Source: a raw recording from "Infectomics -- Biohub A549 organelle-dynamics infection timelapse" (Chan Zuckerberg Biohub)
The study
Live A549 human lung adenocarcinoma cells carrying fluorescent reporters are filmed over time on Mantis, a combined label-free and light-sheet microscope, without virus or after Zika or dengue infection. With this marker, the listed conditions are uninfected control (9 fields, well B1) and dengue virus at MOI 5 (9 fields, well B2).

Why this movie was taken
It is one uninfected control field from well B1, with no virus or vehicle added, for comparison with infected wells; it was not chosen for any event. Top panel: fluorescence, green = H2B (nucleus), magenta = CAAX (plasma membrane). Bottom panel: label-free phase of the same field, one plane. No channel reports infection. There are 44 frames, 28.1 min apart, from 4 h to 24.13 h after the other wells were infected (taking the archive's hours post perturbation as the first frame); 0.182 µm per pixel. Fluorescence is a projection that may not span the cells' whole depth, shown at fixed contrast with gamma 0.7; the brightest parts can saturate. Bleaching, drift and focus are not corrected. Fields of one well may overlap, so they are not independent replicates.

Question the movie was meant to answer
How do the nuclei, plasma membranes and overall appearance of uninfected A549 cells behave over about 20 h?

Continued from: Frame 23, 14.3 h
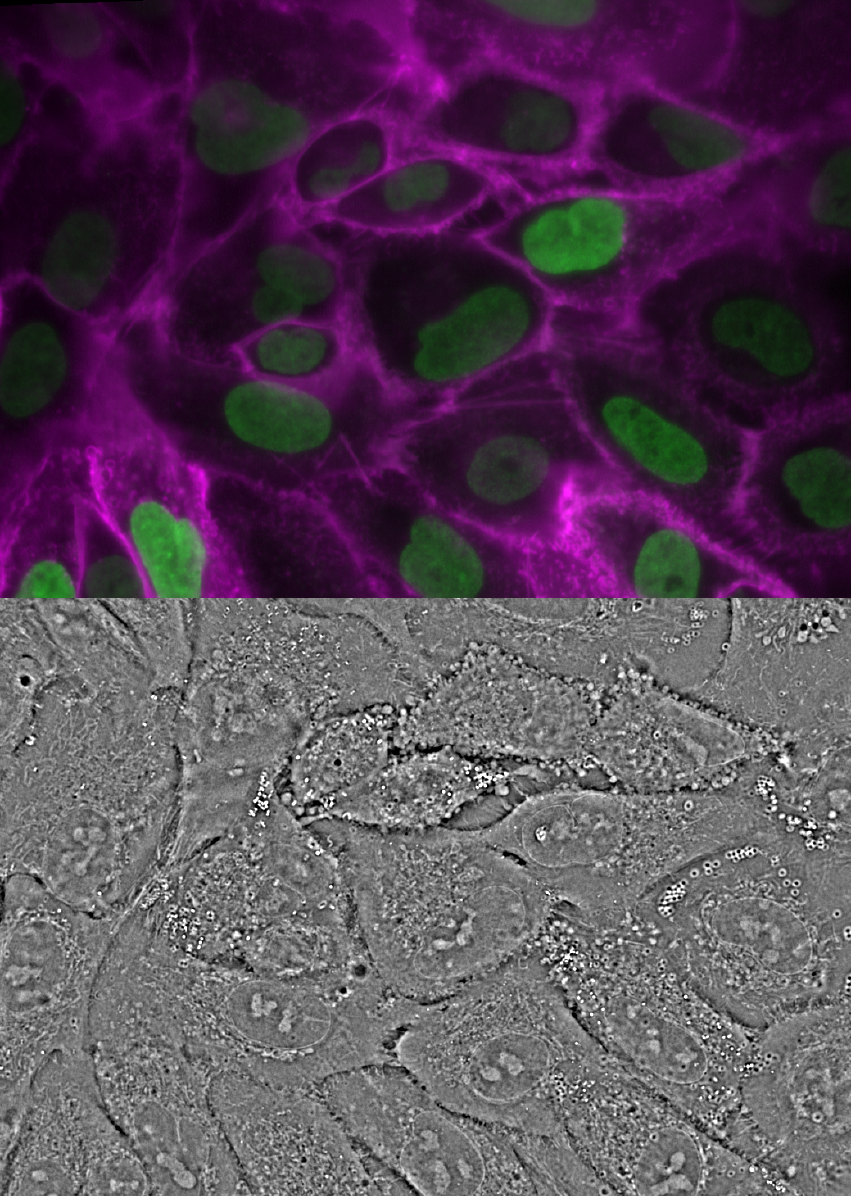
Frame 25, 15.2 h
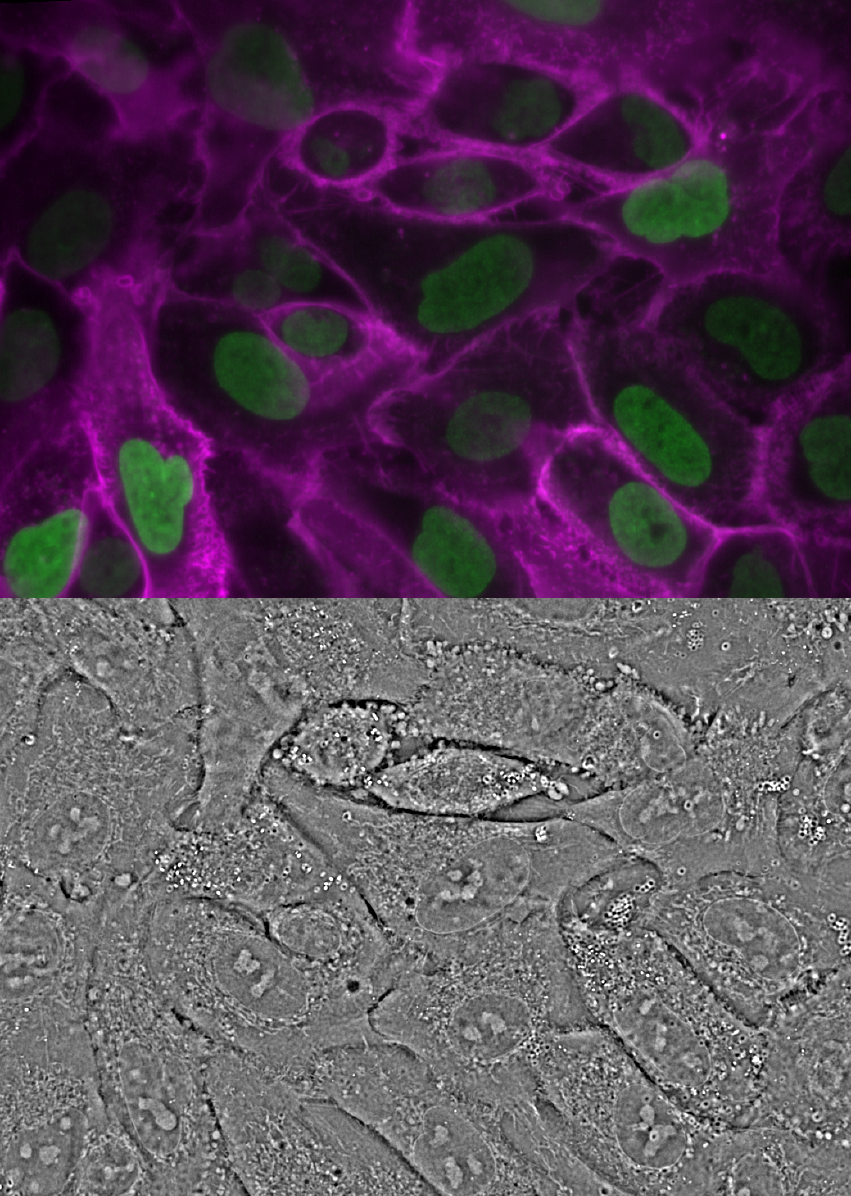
The two-lobed cell keeps migrating as a unit: its nucleus has moved about 19 µm farther from the daughters and turned, now lying against the right-hand blebbing cell. The large cell first seen beside the central gap, recognisable by the small lobe its nucleus has kept, has stretched from a rounded outline into a broad wedge along the daughters' lower side, its nucleus moving about 8 µm toward them. So neighbours again fill space left by a departing cell, although a small cleft persists behind it.

By 15.2 h the right-hand blebbing cell has withdrawn its pointed outer end, leaving a fringe of probable retraction fibres. Blebs along the pair are sparser, hinting that their long contractile state is easing.

The daughters diverge. The lower has become a symmetric spindle with a rounder nucleus. The upper has rounded up, and chromatin that was still waisted at 14.8 h now appears as a small ring-like body with a fainter fragment beside it. Contraction, a nucleus turned or lifted partly out of the projection, or early injury could explain this, so my inference of inherited abnormality is now weaker.

At lower left, the bright, notched-nucleus cell has advanced behind a long, membrane-rich arm.

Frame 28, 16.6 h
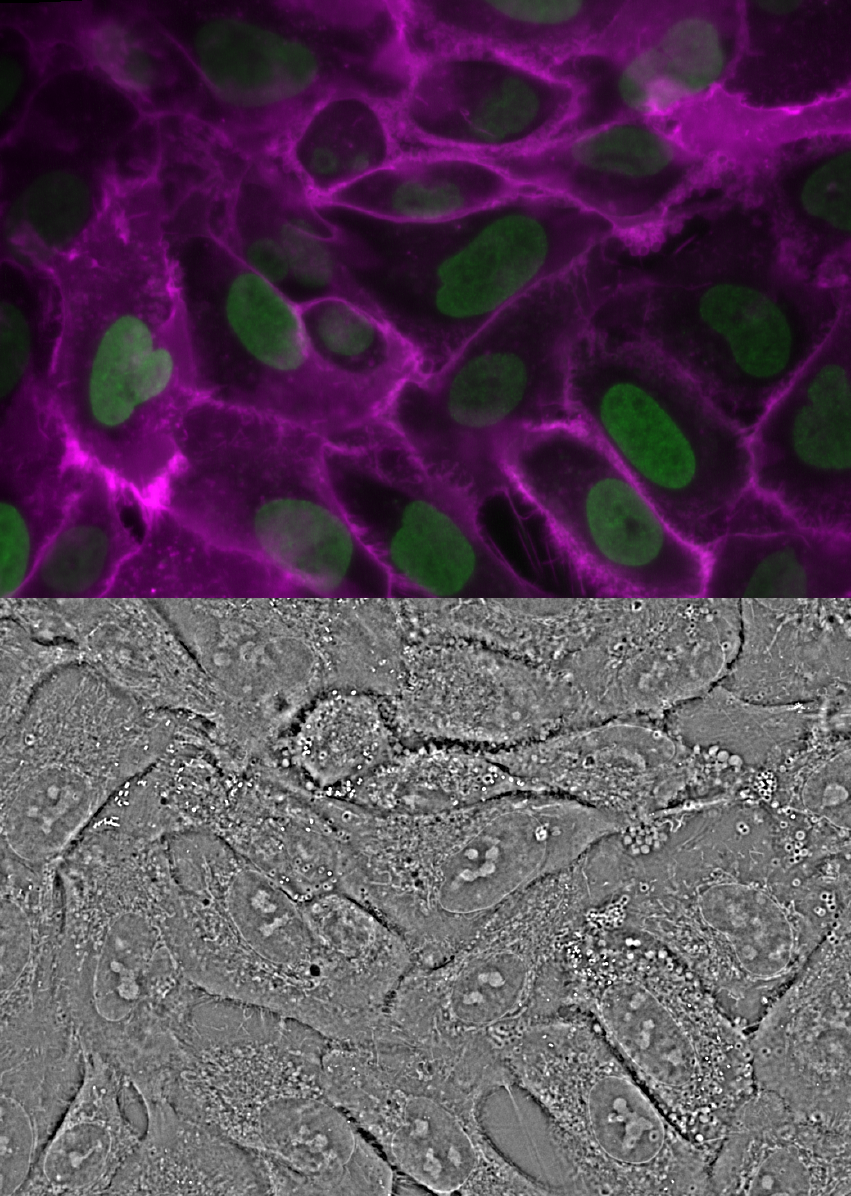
Two migrating cells have each carried their nuclei about 22 µm in 1.4 h, and neighbours are reoccupying the substrate they leave. The two-lobed cell passes the outer end of the right-hand blebbing cell, which re-extends into the vacated space, with blebs at its tip. At lower left, the notched-nucleus cell moves upward while its rear gathers into a bright fold by 15.7 h and then shortens. Actomyosin contraction and adhesion release probably draw that tail in, crumpling excess membrane. A cell enters behind it from below, but to its right a cleft crossed by probable retraction fibres opens by 16.6 h, so filling is incomplete.

The upper daughter remains compact and blebbing. Its chromatin looks like broad, touching lobes at 16.2 h but only two small, faint bodies, one ring-like, at 16.6 h. So large a change within one frame is better explained by a lobed nucleus lifting partly out of the projection in a tall, rounded cell than by the chromatin breaking up, although nuclear fragmentation like its mother's, or early apoptosis, remains possible. Its sister remains a spindle with a single elongated nucleus, so their fates still diverge.

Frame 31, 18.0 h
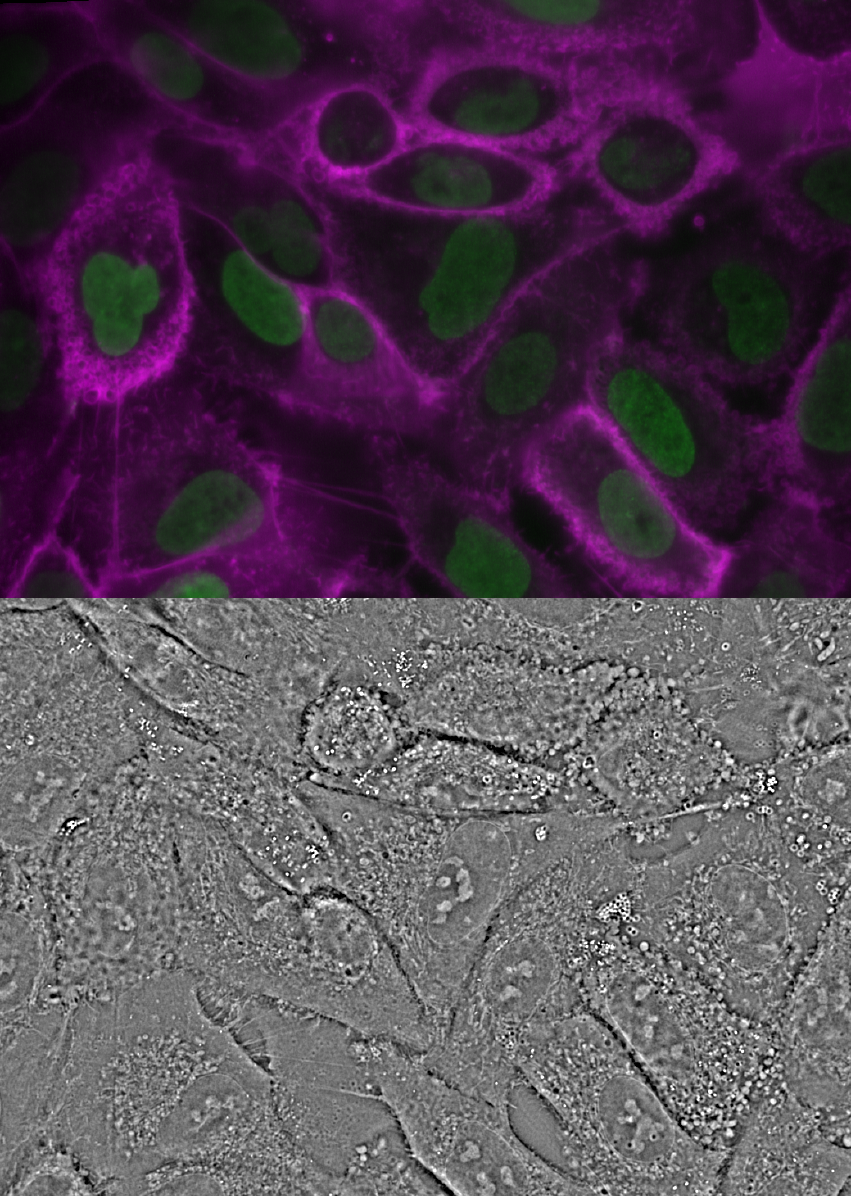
The notched-nucleus cell at left completes its rear release and then switches to blebbing. Its bright tail narrows at 17.1 h and is reduced by 17.6 h to straight strands, probably retraction fibres. By 18.0 h ring-like CAAX profiles, consistent with small blebs, crowd its shortened margin. Actomyosin contraction could both detach the tail and raise the pressure behind these blebs. Its nucleus advances about 12 µm and folds into three lobes without condensing, which suggests mechanical deformation rather than mitosis or apoptosis.

Below it, two cells pull apart: one nucleus shifts left by about 18 µm, its neighbour right by about 10 µm. The cleft between them widens under stretched fibres, so migration opens the sheet faster than neighbours refill it.

The right-hand blebbing cell compacts and blebs all round, so the easing I suggested at 15.2 h was temporary. The upper daughter stays round, with faint chromatin bodies and an intact membrane; after about three hours, slow injury and a persistent nuclear defect both remain possible.

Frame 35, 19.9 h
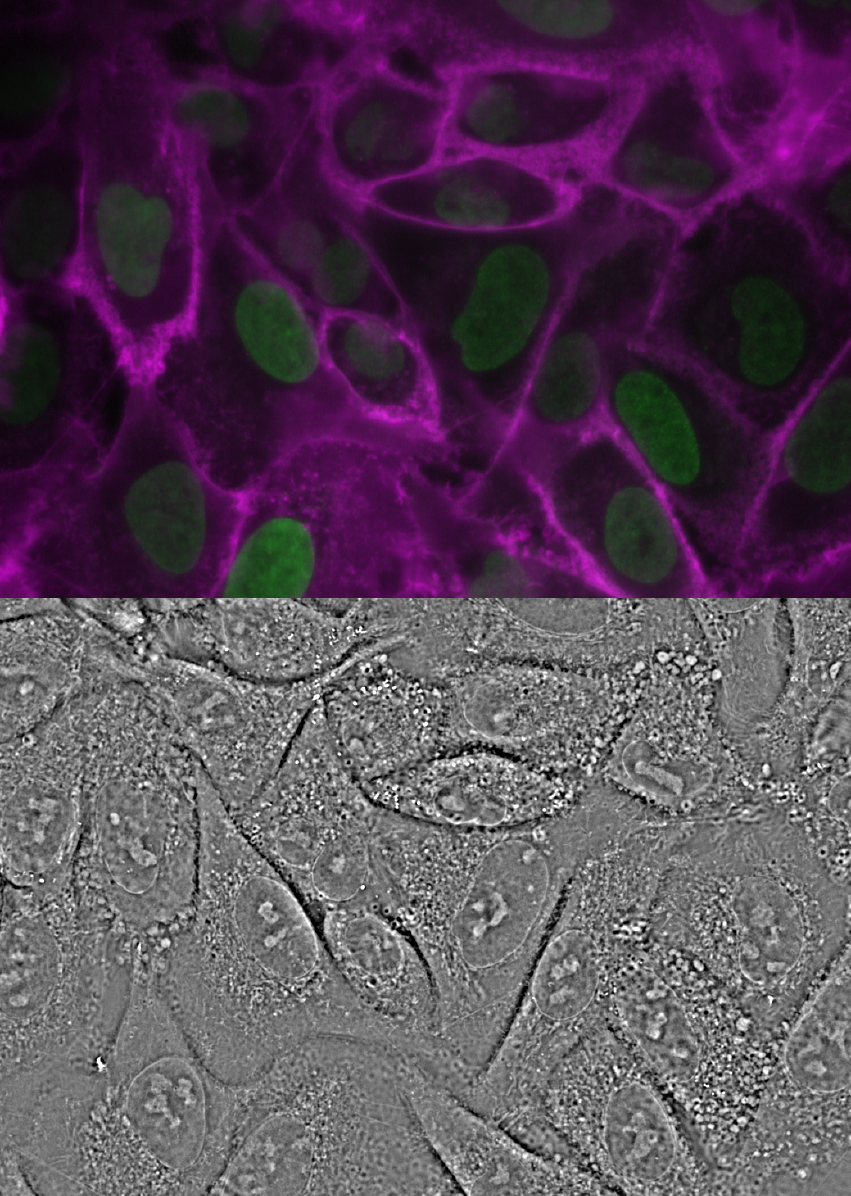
A second cell divides, at the upper edge of the field. The cell whose large notched nucleus passed the daughters still holds smooth interphase chromatin at 18.5 h. By 19.0 h its chromatin is ragged and condensed, by 19.5 h a compact bar sits in a rounded, blebbing cell, and by 19.9 h a smaller, decondensing nucleus lies in a cell that has spread again. That sequence, complete in under an hour and a half, marks mitosis rather than apoptosis; a faint second chromatin mass at the edge at 19.5 h is probably its sister set.

Neighbours now refill the lower cleft faster than migration opens it. By 18.5 h the bright-nucleus cell from below has spread a broad sheet through it, and by 19.0 h its arched front follows the retreating neighbours, so the imbalance at 18.0 h was temporary.

The notched-nucleus cell at left stops blebbing and tapers into a tail of folded membrane; its nucleus advances about 13 µm and smooths from three lobes to two, supporting reversible deformation.

The upper daughter spreads into an angular cell, and by 19.5 h a large, cleft nucleus fills its centre. Its small bodies were therefore probably parts of one lobed nucleus, and apoptosis is unlikely. The right-hand blebbing cell pulls into a smooth-sided triangle, while a small mid-sheet cell draws in its flat skirt.

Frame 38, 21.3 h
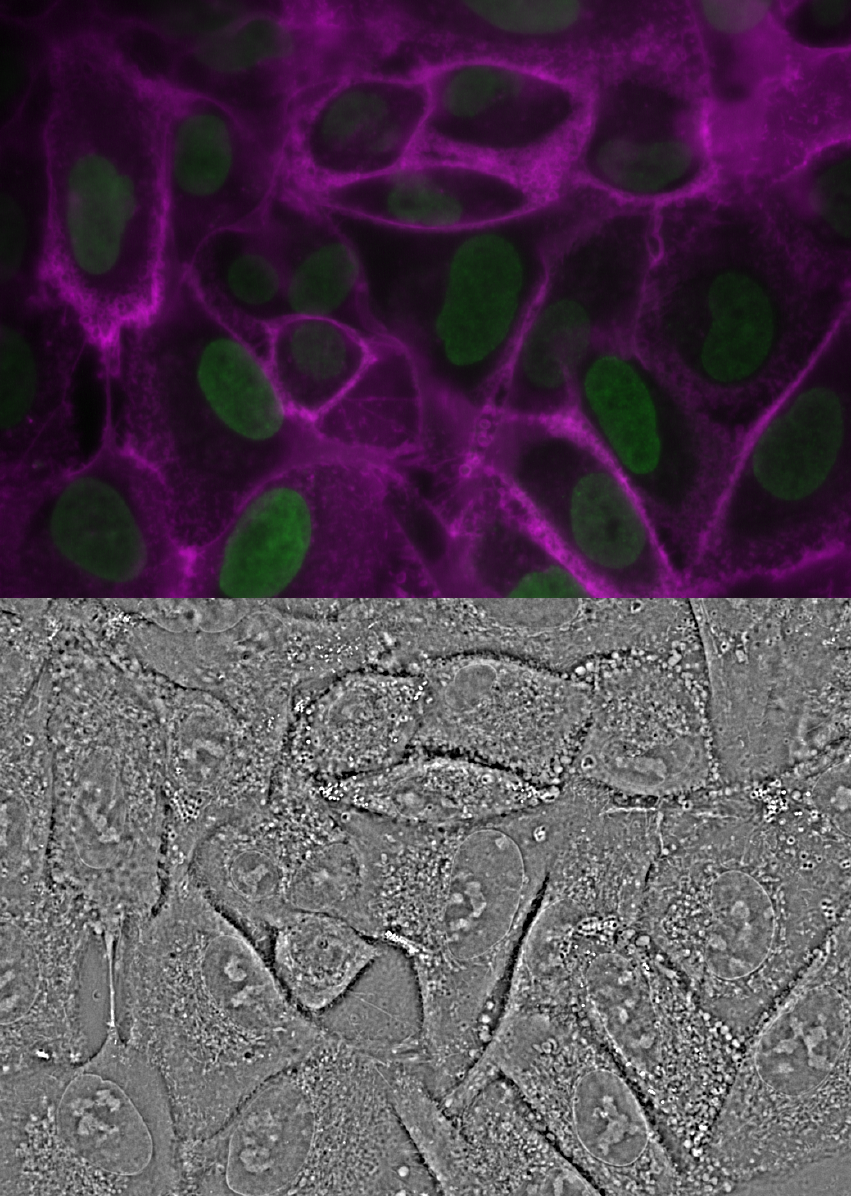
The small mid-sheet cell finishes retracting in a sudden step. It holds its membrane-folded tip through 20.4 h, then by 20.9 h it has pulled back into a compact, taut-edged body. It leaves a triangular space crossed by fine CAAX strands, probably retraction fibres, which thin out by 21.3 h. Adhesions giving way under steady contraction would fit this hold-then-release timing. The space keeps a weak CAAX signal, so a thin neighbouring sheet may already underlie it. The nucleus is rounder but uncondensed, giving no sign of death or mitosis.

Just above, two unequal, faint nuclei that overlapped at 19.9 h sit about 13 µm apart, centre to centre, with no membrane visible between them as their cell broadens. This is the binucleate cell that crossed the narrow end of the central gap around 9.6 h, so its two nuclei have shared one cell for at least half a day.

At the upper edge, two nuclei lie side by side from 20.4 h, as expected of sisters re-forming after the mitosis at 19.0–19.5 h.

At left, the notched-nucleus cell and the cell below separate until only a thin tether spans an enlarged cleft. Most nuclei share a leftward shift, probably drift, so I do not count it as migration.

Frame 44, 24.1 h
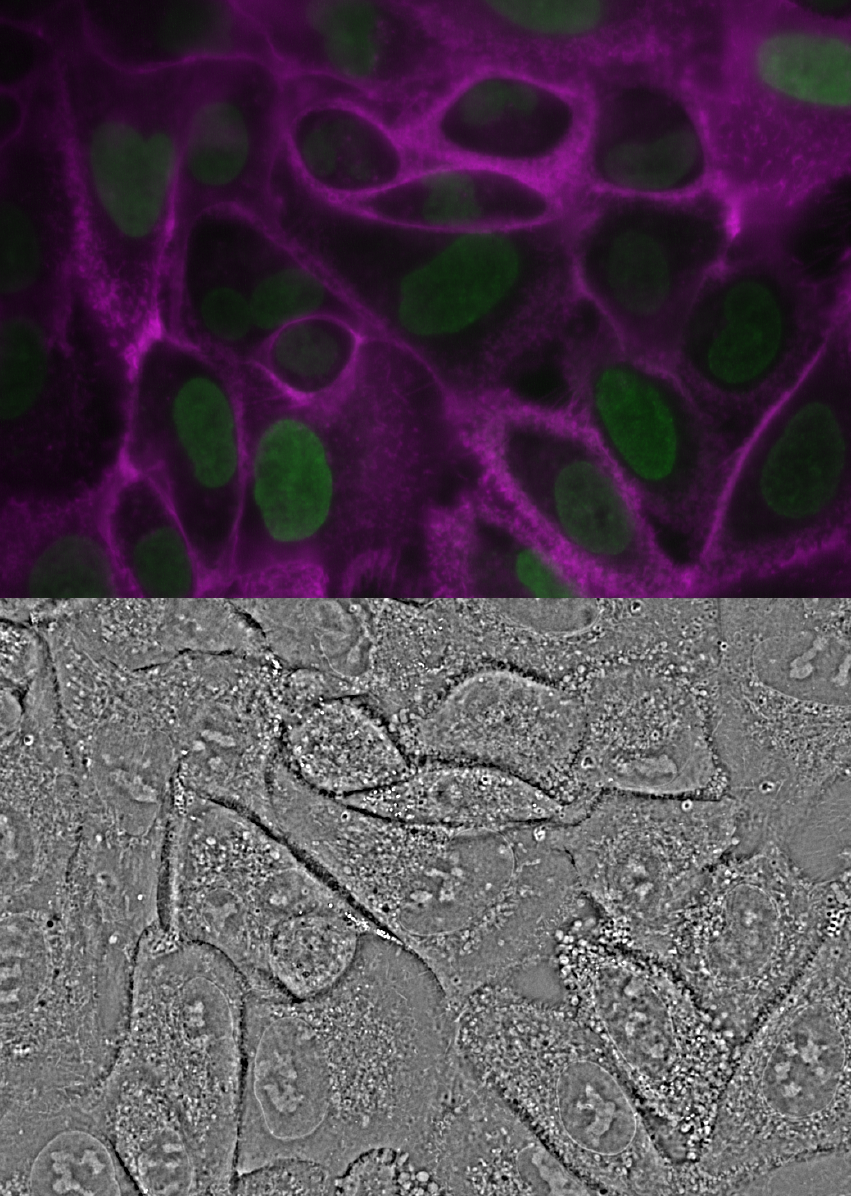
The sheet stays almost continuous as cells trade width for length. The left-hand bright-nucleus cell condenses from a broad shape into a narrow column by 22.7 h, leaving strands on the small mid-sheet cell that are probably retraction fibres. The bright-nucleus cell below follows, its nucleus advancing about 13 µm. Its thin sheet fills the triangular space, supporting my suggestion that a sheet already underlay it. The cleft at left narrows after its tether goes but still shows a small bare strip at 24.1 h, and another bare patch opens near mid-sheet, so refilling is incomplete.

The two unequal nuclei separate to about 15 µm by 22.3 h and then come back together inside one membrane, strengthening the binucleate reading. Their cell now shares a smooth phase outline with the small, CAAX-ringed cell, so the two probably overlap; one plane cannot show whether either encloses the other.

The upper daughter of the first division rounds again by 23.7 h, with lobed, C-shaped chromatin and no visible condensation. Contraction fits, as in its earlier rounding, although its mother rounded before mitosis.

Over 20 h, this control field shows two divisions, reversible blebbing and no evident death.

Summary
A549 cells migrate by coupling actin-driven protrusion at one edge to adhesion release and contraction at another, while neighbours reoccupy the substrate they leave. From 4.0 h the loose sheet spreads into its central gap, nearly sealing it by 14.3 h. Later clefts open under stretched membrane strands, probably retraction fibres; most refill by 24.1 h, but small bare patches remain.

Individual cells switch between flat lamellae and blebbing within one or two frames. One cell stops blebbing between 5.9 and 6.8 h, while the upper pair blebs until late in the movie. Changes in actomyosin tension and cortex attachment probably drive this switch. Nuclei turn, and some fold and smooth again as cells reshape, although one keeps the same small lobe throughout.

Two cells divide. A cell with several chromatin bodies stays motile, rounds at 10.6 h, forms a ragged chromatin plate at 11.5 h and yields two daughters by 12.4 h. One becomes a spindle. The other stays compact for hours, spreads by 19.9 h and rounds again by 23.7 h. Both remain at 24.1 h. A second cell, with a large notched nucleus, condenses its chromatin at 19.0 h at the upper edge of the field and leaves two neighbouring nuclei by 20.4 h.

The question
The movie partly answers it. Nuclei mostly stay uncondensed with clear nucleoli, although several are lobed, multiple or deformed (4.0, 10.6, 24.1 h). Plasma membranes ruffle, bleb, taper and respread, and blebbing reverses without nuclear collapse (5.9–6.8, 19.9 h). The culture changes from subconfluent (4.0 h) to nearly continuous (15.2, 24.1 h), with two divisions (11.5–12.4 and 19.0–19.9 h) and no evident death. Blebbing, rounding or odd nuclei alone therefore cannot mark dengue damage. H2B falls roughly eightfold at its bright end and CAAX about twofold, with comparable fading in other fields of this well, so bleaching is the likely main cause and intensity is a poor baseline. One field cannot give rates, and cells enter and leave view.

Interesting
1. *Few divisions.* About twenty nuclei are usually in view, yet I see two divisions in 20 h, although A549 cells elsewhere divide about every 21 h (PMC4964947). Three other fields of this well show roughly one to four each, so the low count is not peculiar to this field. Light stress, crowding or chance could explain it. The low count is fairly secure, its cause unknown. Count mitoses across all B1 fields, compare with unilluminated cultures, and stain for p21 and γH2AX.

2. *Division despite fragmented chromatin.* The mother divides, and one daughter shows small separate bodies from 15.2 to 18.0 h, but a large, cleft nucleus reappears as it flattens at 19.5 h. The fragments were therefore probably parts of a lobed nucleus lying partly outside the projection. I am confident of the division and of the mother's identity; inheritance of a segregation defect is tentative. Three-dimensional H2B imaging with lamin and centromere labels would test it.

3. *Possible cell-in-cell state.* By 24.1 h a round, CAAX-ringed cell shares a smooth outline with a long-lived binucleate cell. Overlap is simplest, but entosis, known in other epithelial cancers (PMC12524069), is possible; my confidence is low. Test with confocal stacks, differently labelled mixed cells, LAMP1 staining and ROCK inhibition.

